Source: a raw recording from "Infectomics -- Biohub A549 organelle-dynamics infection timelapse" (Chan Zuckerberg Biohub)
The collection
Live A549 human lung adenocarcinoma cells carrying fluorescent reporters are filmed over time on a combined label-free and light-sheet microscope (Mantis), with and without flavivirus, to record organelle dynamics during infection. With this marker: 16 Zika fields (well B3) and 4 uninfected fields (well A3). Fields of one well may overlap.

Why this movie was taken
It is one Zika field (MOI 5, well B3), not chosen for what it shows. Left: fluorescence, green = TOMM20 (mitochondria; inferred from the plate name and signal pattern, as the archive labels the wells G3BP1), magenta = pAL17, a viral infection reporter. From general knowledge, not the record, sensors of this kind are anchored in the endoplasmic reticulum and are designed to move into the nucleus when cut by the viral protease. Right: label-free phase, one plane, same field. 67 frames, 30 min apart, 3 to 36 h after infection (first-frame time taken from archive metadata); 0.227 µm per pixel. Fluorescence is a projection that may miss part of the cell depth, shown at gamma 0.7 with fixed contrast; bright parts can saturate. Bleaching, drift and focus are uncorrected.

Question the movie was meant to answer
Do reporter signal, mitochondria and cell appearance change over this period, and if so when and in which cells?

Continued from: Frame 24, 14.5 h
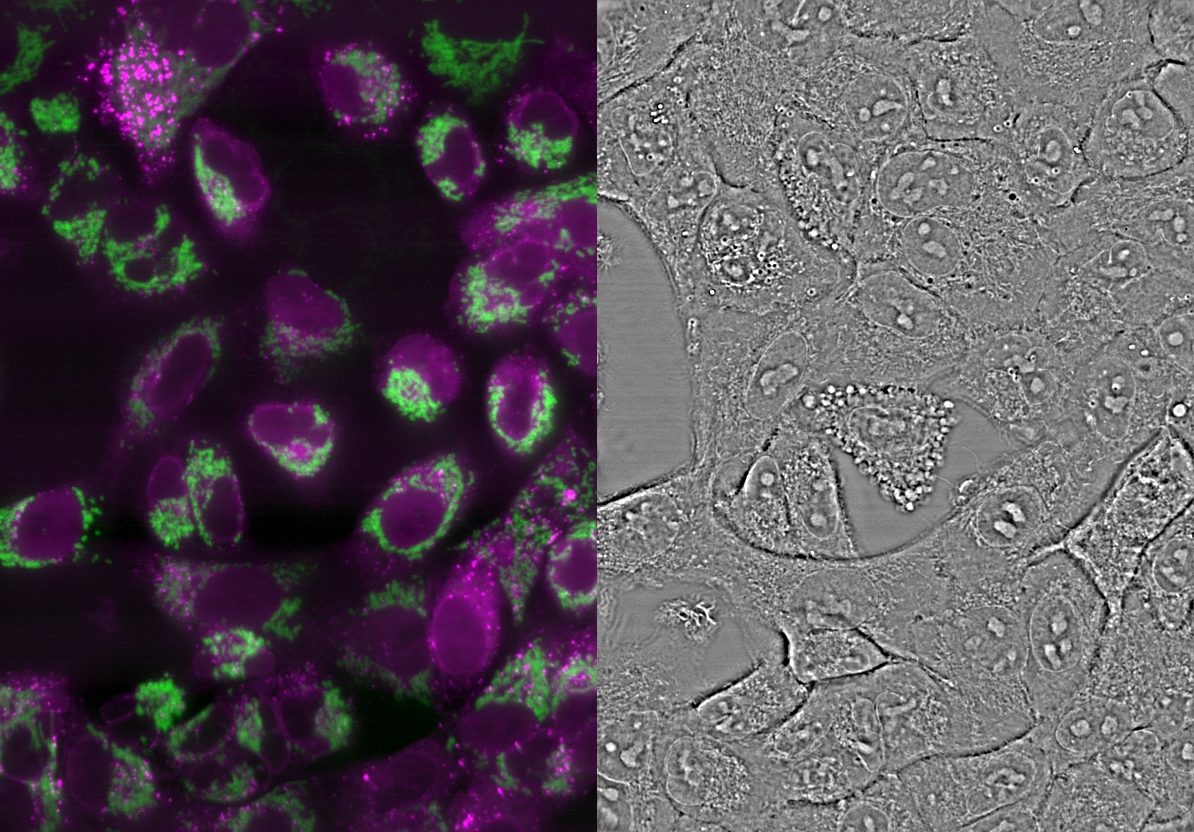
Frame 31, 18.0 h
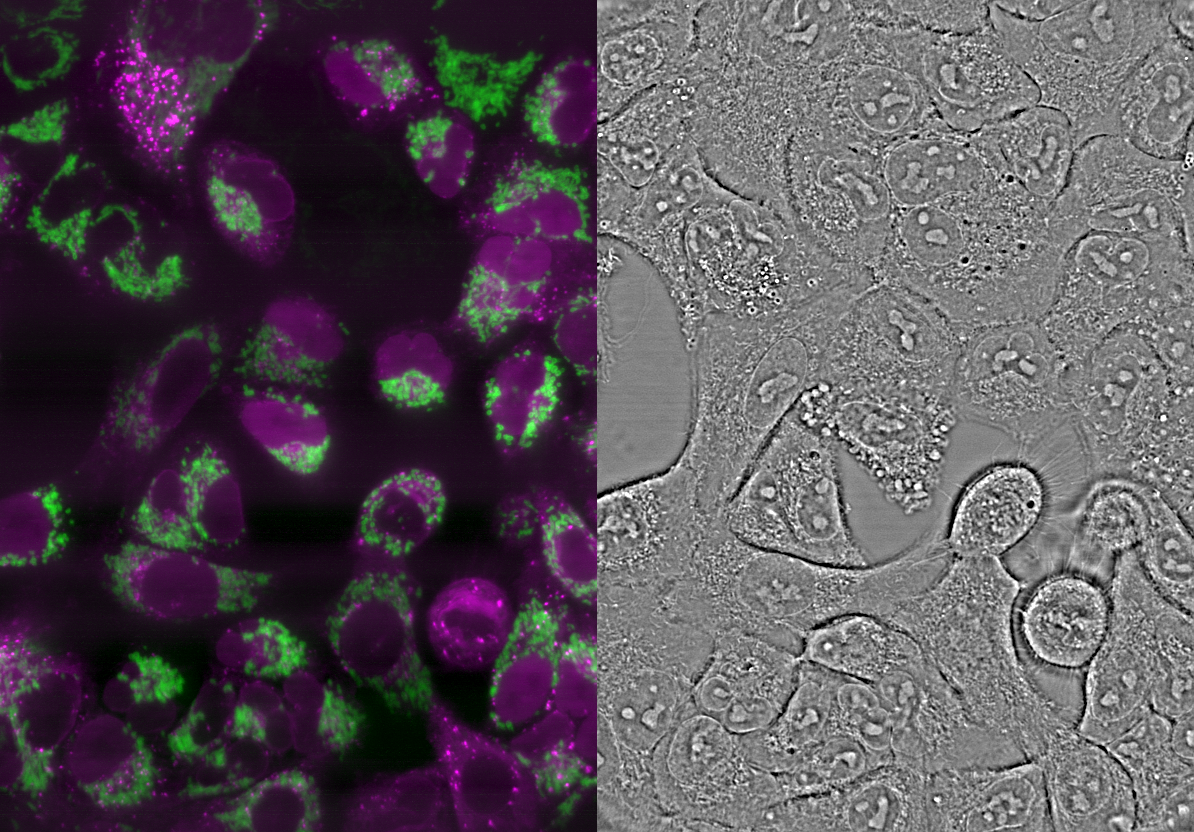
Viral protease is probably now freeing pAL17 in several cells. In the triangular cell, nuclear signal rises as the cytoplasm dims, overtakes it by 17.0 h and is about 1.4 times higher at 18.0 h. Its upper neighbour and several right-hand cells, one with a lobed nucleus, also fill or draw level without dividing in this interval, while uninfected nuclei stay dark. The triangular cell's perinuclear patch is less conspicuous but still present at 18.0 h. An upper-right cell forms a similar patch in a nuclear indentation from about 15.5 h, while its nucleus is still dark. ER clustering at a replication compartment fits both; ER crowding is the alternative.

The cells still enter mitosis, but one round cell is slow to resolve. The angular right-hand cell rounds by 15.5 h with scattered mitochondria, and remains a sphere through 17.5 h, longer than earlier dividers; mitotic delay or detachment could explain this. Between 17.5 and 18.0 h two neighbours round abruptly, leaving retraction fibres and opening gaps. Both nuclei had filled or drawn level with their cytoplasm beforehand. One is the brightest reporter cell: a bar excluding pAL17, matched in phase, is probably a metaphase plate.

Meanwhile, cells spread across and close the lower-left gap by about 16 h, so epithelial motility persists.

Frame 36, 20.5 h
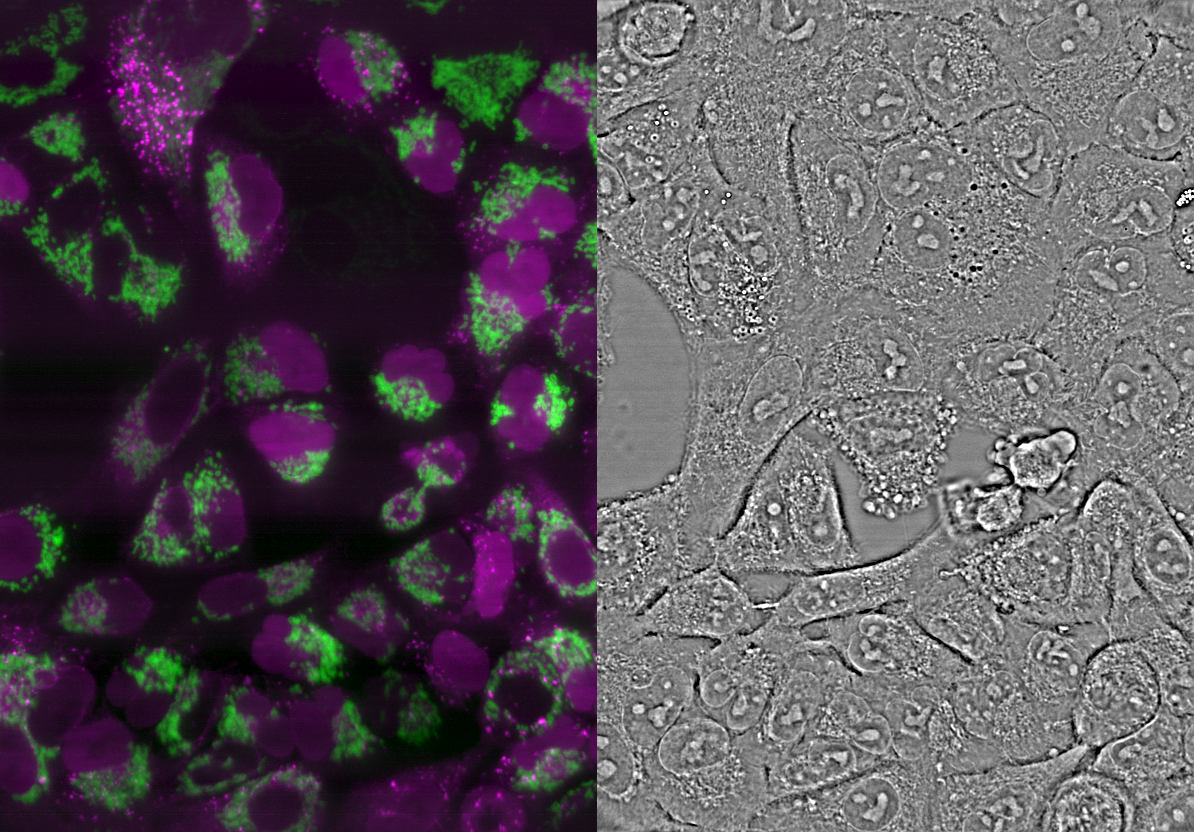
The A549 cells pass through a wave of mitoses that shows much of pAL17 is mobile between nucleus and cytoplasm. The brightest cell cleaves at 18.5 h, its daughters show reporter-ringed nuclei at 19.0 h, and those nuclei fill evenly by 19.5 h and outshine their cytoplasm two- to threefold by 20.5 h. Conversely, a lower-right nucleus loses its pAL17 between 19.5 and 20.0 h as mitochondria ring a dark centre, consistent with mitotic envelope breakdown. Division alone is a poor explanation for the refilling: this cell's nucleus had filled before mitosis, and daughters followed in an uninfected field keep nuclei darker than their cytoplasm for hours. Re-import of reporter that was already cut is likelier.

Two lower cells round and divide within about 1.5 h. The slow sphere probably divided too, since two small cells replace it by 18.5 h and then spread. Another stays round until 20.0 h, then constricts amid blebs, with more reporter in one lobe; abnormal cytokinesis or death remain possible.

Cells not seen dividing in this interval keep converting. The triangular cell and its upper neighbour reach about 1.7 times their cytoplasm, and upper-right nuclei that were dark at 17 h now outshine theirs, one increasingly lobed. Protease release is the best reading, but other nuclei stay dark, including that of the elongated cell beside the left gap.

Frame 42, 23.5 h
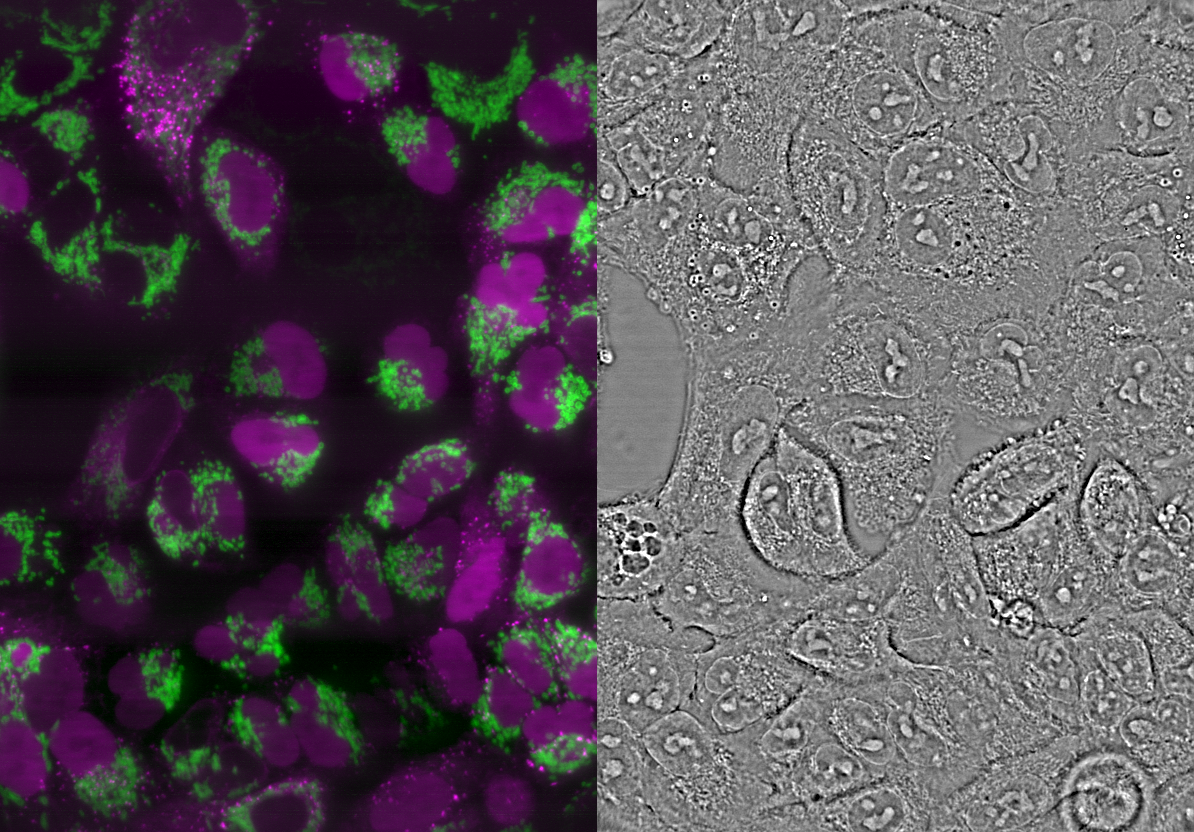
Nuclear accumulation of pAL17 is now widespread and sustained, with nuclear deformation, which makes infection of many A549 cells likely. The triangular nucleus, its neighbour and several right-hand nuclei reach about twice their cytoplasm, and the small cell beside the punctate upper-left cell begins to convert by 23.0 h. Uninfected nuclei remain dark, so leakage with culture age is a weaker explanation. Several filled nuclei are lobed, with mitochondria clustered in the indentation. In Zika-infected A549 cells elsewhere, replication vesicles cluster on one side of the nucleus (PMC13288479), and such a compartment could press on it; pre-existing nuclear irregularity is the alternative. TOMM20-marked mitochondria also become shorter across the field, elongated ones falling from about a quarter to a fifth of the marked area.

The divided cells restore their nuclei. The lower-right dark-centred cell splits by 21.0 h and its daughters regain nuclear pAL17 as they flatten, supporting mitotic envelope breakdown. The blebbing cell yields two unequal cells that survive to 23.5 h, favouring division over death. In the triangular cell, the surface beads disappear between 22.5 and 23.0 h as it spreads, supporting reversible blebbing.

At the left edge, one cell develops large, foam-like vacuoles from about 22 h. Zika can cause ER-derived vacuolation, but blebbing or nonspecific stress could look similar. A lower-right sphere persists throughout, suggesting mitotic delay or detachment.

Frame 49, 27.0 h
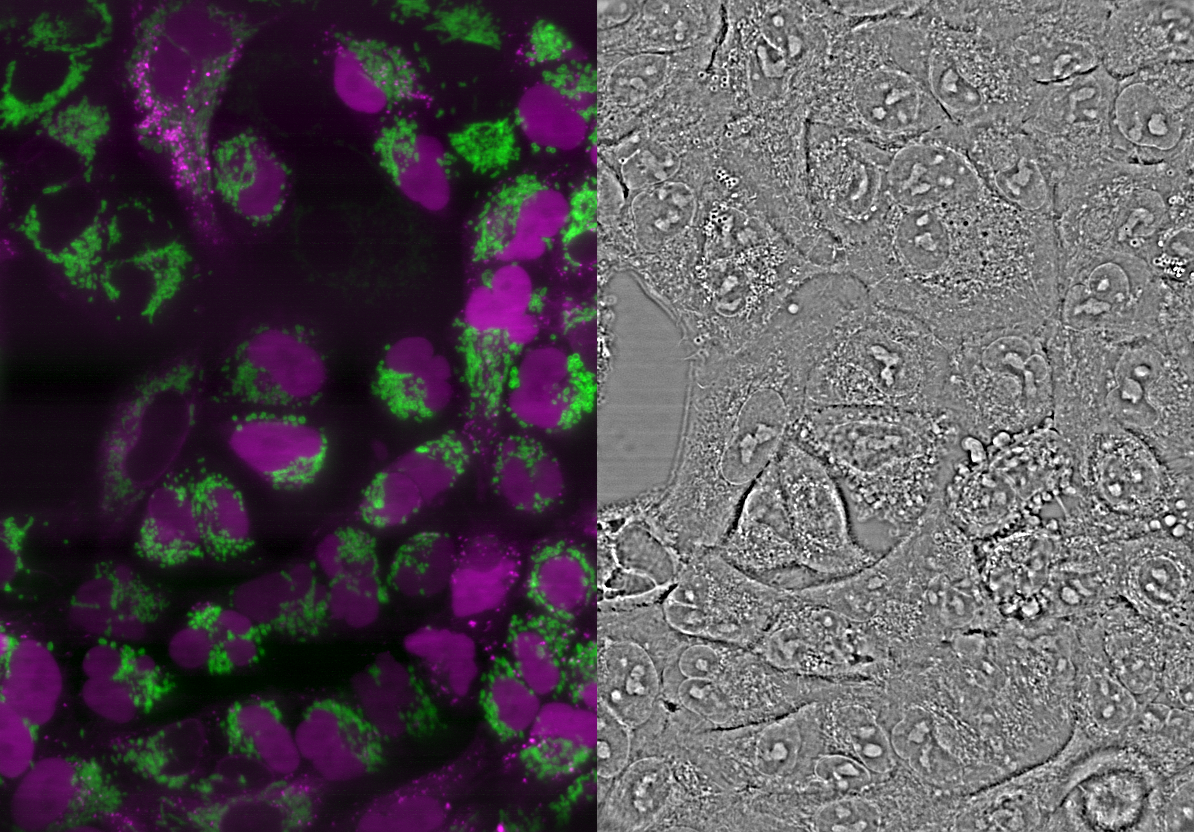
The A549 cells show stronger surface stress at 27 h, and pAL17 release continues to spread one cell at a time. Two right-of-centre neighbours go from mainly marginal beads to coarse blebs across their surfaces, the lower one by about 24.5–26 h and the upper one mostly between 26.5 and 27.0 h. Blebs form where membrane detaches from the actomyosin cortex. Both keep TOMM20-marked mitochondria around nuclei filled only dimly with reporter, whereas the brightest nuclei lie in cells without such blebs, so blebbing does not scale with reporter. Reversible blebbing, early injury or apoptosis all remain possible.

The small cell beside the punctate upper-left cell converts clearly, its nucleus reaching nearly twice its cytoplasm by 25.5 h around a kidney-shaped notch. Below the triangular cell, the left nucleus of a pair also begins to gain. Far upper-left nuclei stay dark in reporter-poor cells. The elongated cell beside the left gap is more informative: it keeps pAL17 in its cytoplasm and nuclear rim, with a nucleus at little over half that level. The triangular cell regains marginal beads while its filled nucleus changes little.

In the left-edge cell, the foam gives way to fewer, larger compartments as it spreads. Merging vacuoles or resorbed blebs could explain this, and its weak pAL17 gives no support for a viral cause.

An upper-right cell rounds by 25.0 h and is replaced by two mitochondrial groups by 26.0 h, so division probably continues. The lower-right sphere still has not resolved.

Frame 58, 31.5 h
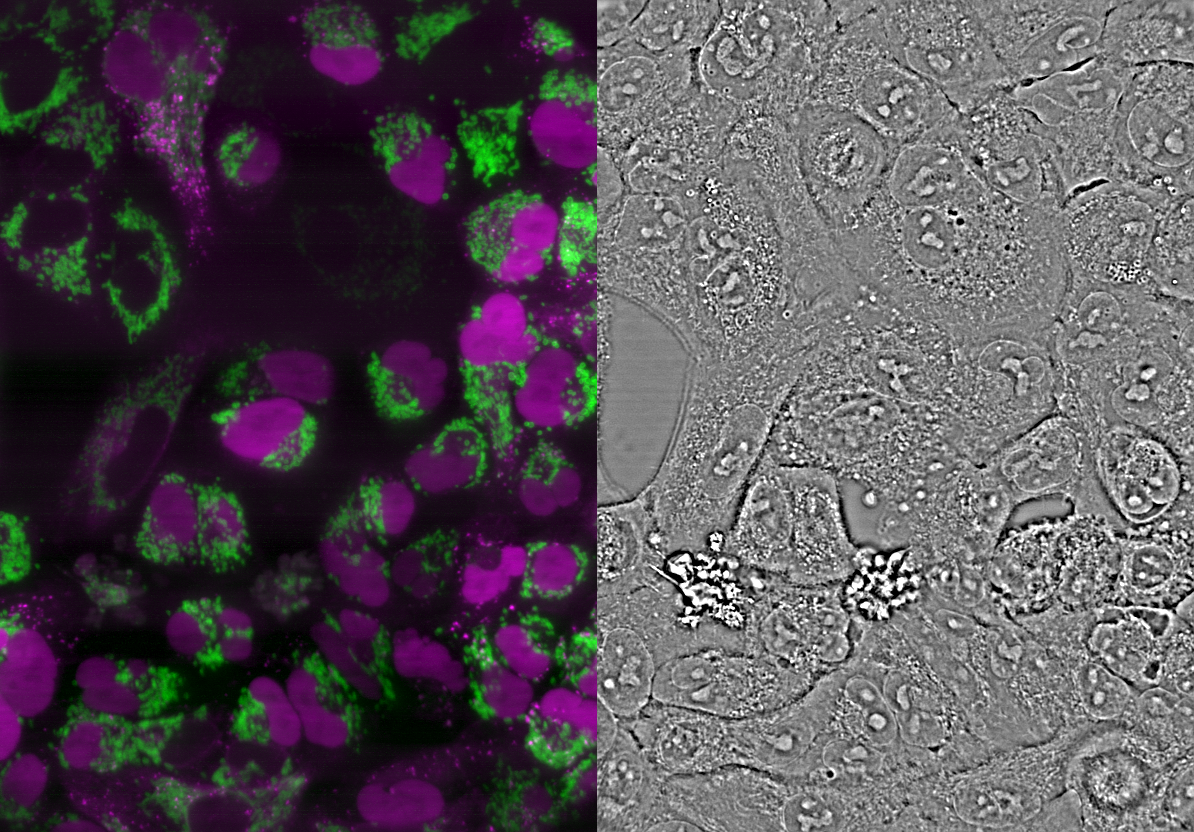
At 31 h the first clear cell deaths have occurred, and they strike cells that were not the heavy blebbers. A flat cell below the small gap collapses into a refractile, blebbed cluster between 29.0 and 30.0 h, and another to its left follows by 31.0 h. Their nuclear pAL17 outlines vanish and TOMM20 dims into a clump. Apoptosis is likely, with later membrane rupture possible. Both cells express little pAL17, but beforehand their lobed nuclei held about twice the signal of their cytoplasm. By that measure both had probably been infected, although nothing here reports what killed them.

The coarse blebs on the right-hand cells instead subside by about 28–29 h, supporting reversible cortical detachment. The upper "cell" I described was probably two neighbours, since its two nuclei move apart, each with mitochondria.

Release reaches further cells. In the pair below the triangular cell, the left nucleus doubles its signal relative to the cytoplasm between 27.0 and 29.0 h, and the elongated, punctate upper-left cell has a nucleus brighter than its cytoplasm by 28.0 h, without visible rounding. That nucleus becomes two-lobed, or two nuclei, by 30.5 h. The elongated cell beside the left gap still keeps its nucleus dark. Many surviving filled cells carry short, rounded mitochondria, consistent with fission or swelling.

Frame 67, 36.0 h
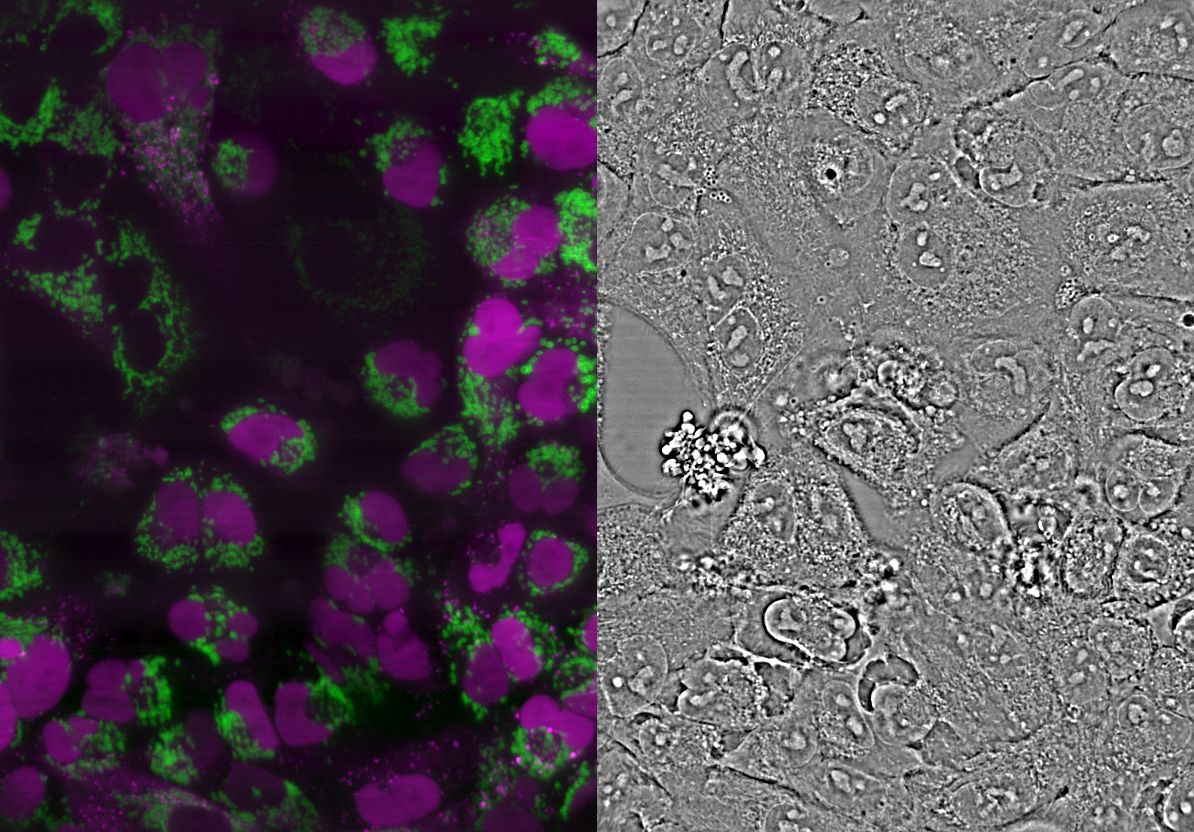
Death spreads through the A549 layer by 36 h and takes cells both with and without freed pAL17. The triangular cell's upper neighbour, whose nucleus held over twice its cytoplasmic signal, contracts and blebs by 32.0 h, then gradually loses TOMM20 and pAL17. The right-hand bleb-covered cell, its nucleus dim but filled and already split into several lobes, collapses by 33.0 h, so heavy blebbing was not always benign, as I had implied. The elongated cell beside the left gap collapses into refractile blebs between 33.0 and 34.0 h. It had kept pAL17 in its cytoplasm and nuclear rim, with the nucleus at about half to two-thirds of that level, so it may be a bystander or an infected cell with too little protease to report. Apoptosis with later membrane leakage fits all three; virus, bystander stress or imaging damage could be the cause. Uninfected fields show only occasional collapsed cells by this time.

The brightest nuclei mostly survive. Below the small gap, one nucleus becomes multilobed and another grows a bud by 33.0 h; both persist, with mitochondria alongside. Replication-compartment pressure or abnormal nuclear architecture could explain this. The upper-left elongated cell keeps two reporter-filled profiles while its puncta thin out, consistent with redistribution, but its left-hand neighbours stay dark with little reporter. Uninfected nuclei stay darker than their cytoplasm to the end, so protease cutting is the likeliest cause of filling.

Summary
Zika translates its polyprotein at the ER, where NS2B-NS3 protease should cut an ER-anchored pAL17 and let it enter the nucleus. From 3 to about 12 h, the A549 cells behave as a motile, dividing layer. pAL17 stays in perinuclear haze, nuclear rims and puncta, and most nuclei are darker than their cytoplasm. TOMM20-marked mitochondria surround nuclei or cluster beside them and are shared at division. Mitoses recur, with a second wave at about 18–20 h.

Nuclei then fill cell by cell while their cytoplasm dims. The first gain signal at about 12.5–14.5 h, the triangular cell crosses over at 16.5–17 h, upper-right nuclei by 18.5–20 h, and stragglers at 23–29 h. Most reporter-expressing cells are filled by 23.5 h, including many not seen dividing as they filled. Many of these nuclei become lobed, with mitochondria in the indentation. Surface beading comes and goes and also occurs in uninfected cells. From 29–30 h some cells collapse, probably by apoptosis, losing TOMM20 and pAL17; most survive to 36 h.

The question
Reporter signal clearly changes: compare 3.0, 7.5 and 14.5 h with 23.5 and 36.0 h. Across the field, the correlation of pAL17 with TOMM20-rich cytoplasm falls from about 0.65 to near zero, and to about 0.15 in a second Zika field. In three uninfected fields it remains about 0.5 and nuclei stay dark to 36 h, after divisions too. Protease release is therefore the likeliest cause; leakage, culture age or mitotic mixing alone fit poorly. Each condition is one well, so this is not independent replication. In other work, a related sensor began moving to the nucleus about 8 h after dengue infection (PMC9640912). Some left-hand cells express too little reporter to score. The elongated cell beside the left gap is scorable and stays unconverted until it dies.

Mitochondria gather at nuclear indentations and shorten modestly after about 20 h: elongated ones fall from about 26% to 18% of TOMM20 area, and from 29% to 19% in the second Zika field, while uninfected fields end at about 29%. Cell appearance changes through nuclear lobing, mainly after 15 h, and deaths after 29 h.

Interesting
1. Reporter-filled nuclei become lobed around a mitochondria-rich pocket (23.5, 36.0 h), and some cells show a pAL17 patch there before filling (14.5–18 h). Zika concentrates ER in perinuclear replication compartments (PMC10754076), which cluster on one side of A549 nuclei (PMC13288479). Confidence is moderate, because some nuclei are irregular from the start. Staining dsRNA, NS3 and lamin, with a protease-dead reporter, would test it.

2. Daughters of the brightest cell fill their nuclei by about an hour after cleavage (18.5–19.5 h). The parent's nucleus had already filled, and daughters followed in an uninfected field stayed dark, so re-import of cut reporter is favoured. Confidence in the refilling is high, in its cause moderate. An uncleavable reporter followed through division would test it.

3. Reporter brightness does not predict death. Four of the five followed deaths had filled nuclei, two or three of them dim, while the elongated cell had not converted and the brightest nuclei mostly survive. Since most cells had filled, no enrichment can be claimed. Bystander signals, unreported infection or illumination could each contribute; RIG-I sensing protects Zika-infected A549 cells from apoptosis elsewhere (PMC7349056). Confidence is low given few deaths. Caspase imaging, viral-antigen staining and interferon blockade, with illuminated uninfected controls, would help.

